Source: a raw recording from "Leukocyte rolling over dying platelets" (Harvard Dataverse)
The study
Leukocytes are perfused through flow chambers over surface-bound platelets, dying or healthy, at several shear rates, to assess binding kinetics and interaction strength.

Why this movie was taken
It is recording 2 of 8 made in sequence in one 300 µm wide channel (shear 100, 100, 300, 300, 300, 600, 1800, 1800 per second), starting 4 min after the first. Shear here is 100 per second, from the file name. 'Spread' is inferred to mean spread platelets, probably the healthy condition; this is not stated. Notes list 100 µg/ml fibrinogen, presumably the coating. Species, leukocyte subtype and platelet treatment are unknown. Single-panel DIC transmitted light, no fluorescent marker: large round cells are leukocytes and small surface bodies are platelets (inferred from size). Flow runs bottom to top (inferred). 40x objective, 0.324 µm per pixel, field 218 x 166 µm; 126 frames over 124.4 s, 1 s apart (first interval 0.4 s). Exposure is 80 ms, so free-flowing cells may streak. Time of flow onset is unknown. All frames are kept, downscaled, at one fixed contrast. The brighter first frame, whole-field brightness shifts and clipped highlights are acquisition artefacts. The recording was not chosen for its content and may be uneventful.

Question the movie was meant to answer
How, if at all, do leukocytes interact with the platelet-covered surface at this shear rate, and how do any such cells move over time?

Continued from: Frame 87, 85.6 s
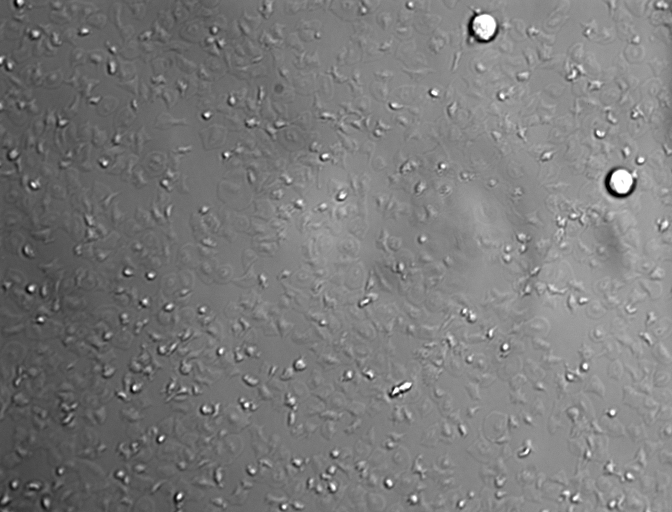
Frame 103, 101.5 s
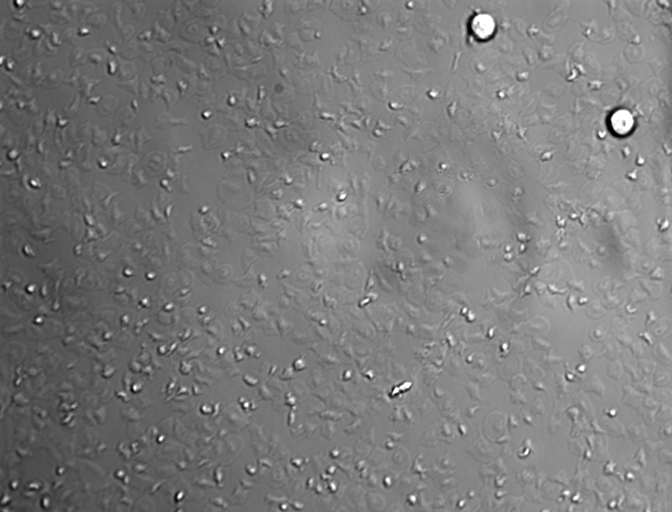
The remaining roller frees itself from its near-stop and moves on, so the compact, angular platelet delayed it without capturing it. It creeps at about 0.8 µm/s with a slight sideways shift, nearly halts again at 0.2 µm/s beside that platelet, then resumes at about 1 µm/s and leaves it attached. A slip of about 8.5 µm follows between 93.5 and 96.5 s, some 6.5 µm of it within one second, carrying the cell over another small platelet, before it slows to about 1 µm/s or less beside a further compact one.

Probably a few loaded bonds failed, and new ones caught the cell downstream. Because one raised platelet accompanied braking while another was crossed during the slip, local bond number or orientation probably matters more than platelet height.

The cell's net 19 µm in 16 s again shows rolling without progress to arrest. The other leukocyte edges on by roughly another third of a micrometre downstream and as much sideways relative to the surrounding platelets. This continues its earlier shift and makes very slow creep more likely than measurement error: its many or long-lived bonds probably still turn over, but rarely. Faint streaks at 88.6 s suggest free cells passing, but none binds.

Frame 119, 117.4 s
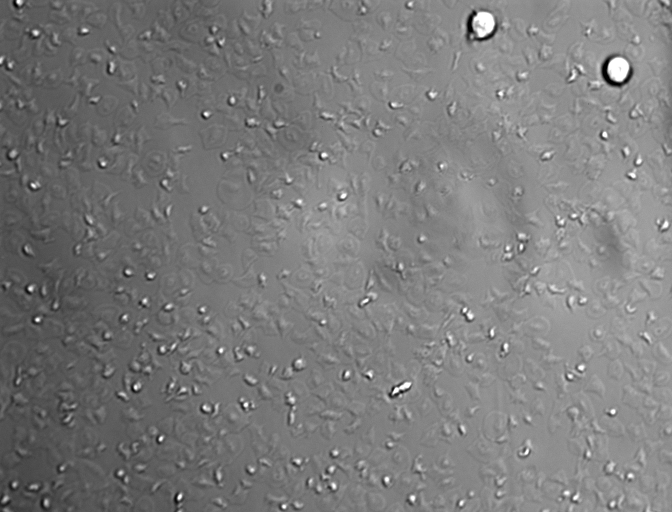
The remaining roller is still replacing bonds about as fast as it loses them, covering about 17 µm in 16 s without a long slip or a lasting stop. It starts at roughly 0.7 µm/s beside the compact platelet, quickens to 1.5 to 2 µm/s after clearing it, nearly stops for a second around 113.5 s, then recovers to about 1.2 µm/s. It slows alongside an angular platelet cluster, where its edge may gain extra bonds, though chance turnover would look the same. A sideways swing of about 2 µm by 109.5 s partly reverses, consistent with off-centre attachments. The platelets it uncovers stay attached, and its changing inner marks again fit turning.

A further leukocyte travels along the field edge, mostly out of view. Only its dark rim shows, from 106.5 s, and it advances downstream about 26 µm in 7 s in uneven steps, from under 1 µm to about 8 µm per second, before leaving by 114.4 s. That is as slow and irregular as the other rollers, so it is probably also rolling; where it first attached cannot be seen.

The firmly held leukocyte edges roughly another 0.4 µm downstream relative to the platelets, with the small bump still at its upstream side, which strengthens the case for very slow creep.

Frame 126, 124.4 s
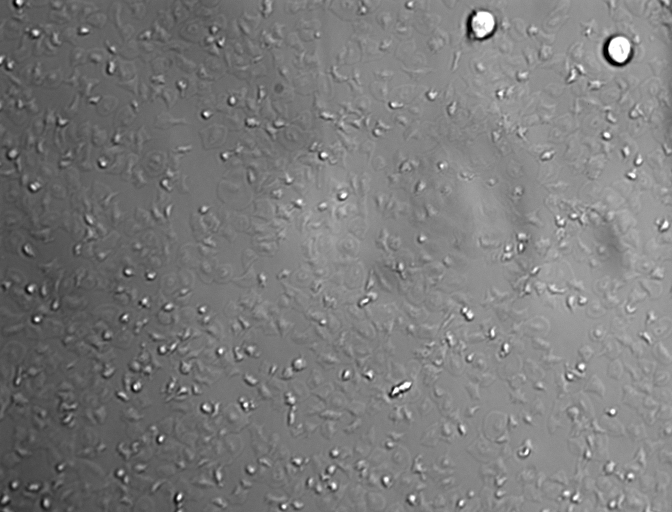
The remaining roller is still rolling when the recording ends, covering about 6.5 µm in 7 s without a long slip or a lasting stop, so bonds are again replaced about as fast as they fail. It moves about 1.2 µm in the first second, only 0.3 µm in the next, then recovers to 1.3 µm and continues at about 0.8 to 1.1 µm/s.

The other leukocyte stays within about 0.2 µm of its place over these seconds, too short a time to reveal its very slow creep. After two minutes, one cell rolls and one stays almost fixed under the same flow, which fits selectin-like rolling beside firmer, perhaps integrin-based, adhesion; the receptors remain unproven.

One compact platelet just off the roller's wake changes its outline and edges about 0.6 µm sideways while its neighbours hold. It may be pivoting on a loose attachment or moving actively, since the shift runs across the flow.

Streaks of about 50 to 60 µm at 118.4 and 121.4 s imply free cells at roughly 0.6 to 0.75 mm/s or more. None binds in these seconds, while the existing adhesions persist.

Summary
The surface is a dense, incomplete carpet of platelets at mixed stages of spreading. Leukocytes bind it through links that break and re-form under flow, probably PSGL-1 with platelet P-selectin. Three leukocytes were already attached at 0 s. The first roller travelled about 98 µm by 55.7 s (roughly 1.8 µm/s), starting near 3 µm/s until 11.9 s and then averaging about 1.4 µm/s; it slipped out of view by 64.7 s. The second travelled about 140 µm over the whole recording (roughly 1.1 µm/s). Both paused, crept, slipped and were caught again, mostly out of step, so each cell's own few bonds probably set its pace. The third stayed almost fixed. At 63.7 s a further leukocyte was held for a moment against the downstream side of this third cell, and from 106.5 s another moved slowly along the field edge (about 26 µm in 7 s). The three cells fully in view remained round, without visible spreading. Streaks implied free cells moving near 0.5 to 1.4 mm/s, hundreds of times faster than the rollers, and none was seen to bind lastingly. Platelets stayed attached where leukocytes crossed them, and raised platelets braked the rollers inconsistently.

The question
Leukocytes do interact with the platelet surface at 100 per second: two showed slow, irregular, sustained movement best explained by rolling, a third partly visible cell probably did the same, and one held firmly. Frames at 0.0, 11.9, 32.8 and 55.7 s show both rollers advancing past the nearly stationary cell, and the second is still rolling at 124.4 s. The pauses around 20 and 30 s reversed, and neither roller progressed to lasting arrest. The one new contact seen lasted less than two seconds.

The answer is partial. Motion is clear, but turning is only suggested by changing internal marks. So few cells cannot give reliable rates, the initial capture of the main three preceded the recording, and no label, receptor block or platelet-free control identifies the bonds or shows that platelets, rather than fibrinogen, supply them.

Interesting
1. A leukocyte paused against an already adherent one at 63.7 s. This may be secondary capture, which in other work uses L-selectin and PSGL-1 [PMC6527602], or a brief platelet tether in the sheltered wake. Low to moderate confidence, since one frame shows it; faster recording with L-selectin blocked would test it.

2. Rolling lasted up to two minutes without arrest or spreading. On immobilized P-selectin, neutrophil β2 integrins can become activated within about two minutes even without added chemokine [PMC9692129], so time alone may not explain this; integrin ligand, activation or cell type might. Moderately confident, since few cells were followed. Adding a chemokine, or blocking P-selectin and Mac-1 separately, would test this.

3. The arrested leukocyte creeps. After correction for image drift it shifts about 1.5 µm sideways, mostly in the first 40 s, and 1.1 µm downstream, nearly all after about 77 s, ending against a small platelet that lay just downstream. Moderate confidence; a platelet and leukocyte membrane label would show which bonds move.

4. Several compact platelets shift 1 to 2 µm over the movie while most neighbours move less than 0.5 µm, and one moves about 2 µm upstream, so flow alone does not push them. They may be pivoting, spreading or migrating, as platelets do on fibrinogen in other work [PMC7666582]. Low to moderate confidence; track labelled platelets with and without flow or an Arp2/3 or myosin inhibitor.

